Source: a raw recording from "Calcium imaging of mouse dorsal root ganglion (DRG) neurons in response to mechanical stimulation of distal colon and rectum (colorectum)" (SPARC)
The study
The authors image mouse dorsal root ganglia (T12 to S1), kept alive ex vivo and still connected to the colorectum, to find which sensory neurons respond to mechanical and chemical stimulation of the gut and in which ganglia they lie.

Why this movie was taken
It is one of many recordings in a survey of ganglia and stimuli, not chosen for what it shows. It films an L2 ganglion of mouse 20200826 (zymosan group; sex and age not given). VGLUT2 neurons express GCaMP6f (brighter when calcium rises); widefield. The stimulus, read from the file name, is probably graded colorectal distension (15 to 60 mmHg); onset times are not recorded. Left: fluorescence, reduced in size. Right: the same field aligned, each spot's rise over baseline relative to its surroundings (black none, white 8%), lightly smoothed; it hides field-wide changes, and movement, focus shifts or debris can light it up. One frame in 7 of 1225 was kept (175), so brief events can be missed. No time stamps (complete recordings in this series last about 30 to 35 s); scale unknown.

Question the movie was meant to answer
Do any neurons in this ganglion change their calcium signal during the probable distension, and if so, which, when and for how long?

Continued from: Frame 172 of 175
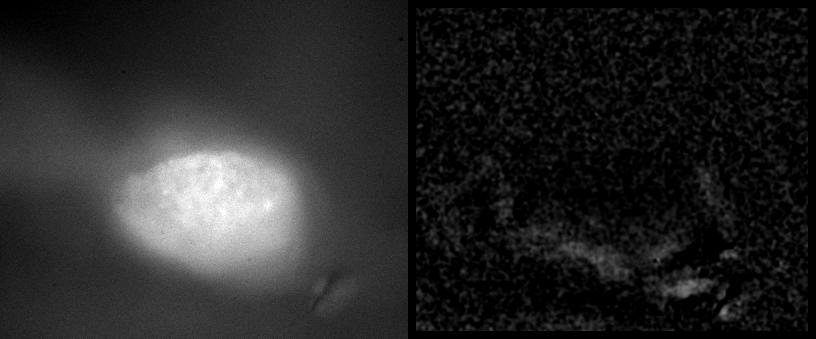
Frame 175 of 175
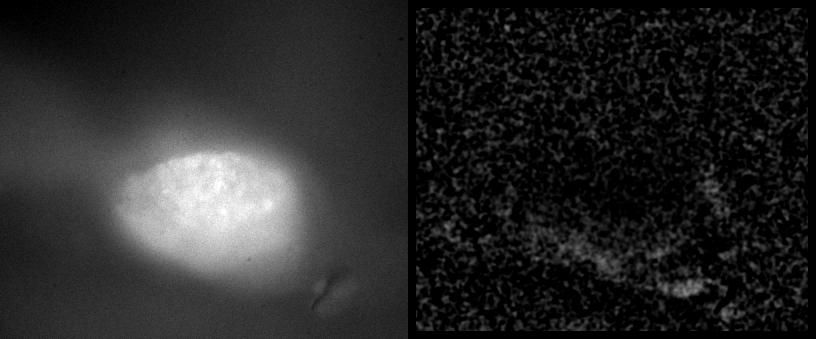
The ganglion ends the recording close to its recovered position, and its neurons show no discrete calcium response. The lower-flank band, far-margin rim and patch beside the debris persist through the last kept frames, about 0.6 s if the recording lasted 35 s. A faint streak at the nerve-side end follows the ganglion's outline and sinks into noise by frame 175, so edge motion explains it better than a soma. The coarser speckle in that frame extends beyond the tissue, so it is noise, not many weakly active neurons.

Across the kept frames, no resolved neuron gives a convincing response of its own, and the clearest events are four timed displacements of the whole ganglion, probably the pressure steps felt as a pull. Colonic afferents may simply be absent here: tracing from the mouse distal colon labels mainly L6, with fewer cells at S1 and T13 to L1 (PMC11263295). They could also be below threshold or out of focus, and motion could hide weak ones. Because brief signals may fall between kept frames, this does not show that L2 neurons ignore distension.

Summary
The ganglion's pseudounipolar neurons would report gut stretch through mechanically gated channels in their endings. Spikes reaching the soma would then admit calcium and brighten GCaMP6f. In this recording the neurons kept a stable pattern of brighter and dimmer somata, and none showed a discrete rise and decay. What changed was the position and focus of the whole ganglion.

Times assume a 35 s recording. The ganglion was held away from rest four times, at about 1.8 to 6.4 s (frames 9 to 32), 8.2 to 12.8 s (41 to 64), 14.6 to 19.2 s (73 to 96) and 21.2 to 25.8 s (106 to 129). Each hold lasted 24 kept frames, with 8 or 9 of rest between. The first two moved it by under 0.5% of its length, the third by up to 1%, the fourth by up to 7%, toward the upper margin while the lower half blurred. After the last release it stayed 1 to 2% from its starting place. A similar preparation used 5 s steps of 15, 30, 45 and 60 mmHg (PMC6513768), so these are probably the four pressure steps pulling the ganglion through its nerve. No pressure trace confirms it.

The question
I saw no resolved neuron change its calcium signal, so I can name no responder, onset or duration. The probable step times now give windows to judge against, and no soma changed on its own in any of them. A test transient of about 8%, soma-sized and fading over a second, would have been recovered in the resolved part of the ganglion; one of 5% would often have been missed. The same search finds many candidate signals in an L6 recording. The quieter frames (1, 72, 175) show edge bands without soma-sized spots. Frames 73, 106 and 130 show the largest signals switching with tissue position. The upper ganglion's raw brightness did not rise during any hold, which argues against a ganglion-wide response. The lower-corner and flank patches had no independent time course. The movie argues against a strong response in a resolved, in-focus soma, but does not show that L2 neurons ignore distension. Brief, weak or deep responses could be missed, and tracing from the distal colon labels mainly L6, with fewer cells at S1 and T13 to L1 (PMC11263295).

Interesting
1. The four holds share one schedule and the last two are successively larger. A second recording of this ganglion shifts at nearly the same frames, and an L2 and a T13 ganglion from other mice show late holds of similar length and spacing; a shear-flow recording does not. The debris moved farther than the somata, so a rigid stage shift is unlikely. Confidence is high in the timing, moderate in distension as the cause. Test: record colon pressure with the images, then repeat with the nerve slack.

2. The third hold eased before its release, whereas the fourth recoiled, wavered and was drawn out to its maximum just before letting go. This could reflect colon contractions against the held pressure, yielding tissue or an unsteady fluid column. Confidence is high in the difference, low in its meaning. Test: film the colon while recording pressure, and repeat after blocking smooth muscle contraction.

3. The somata differ in steady brightness, possibly through GCaMP expression, resting calcium or depth. Confidence is high in the difference, low in the cause. Test: add a calcium-insensitive marker, image in depth, and finish with high potassium to check that neurons can respond.

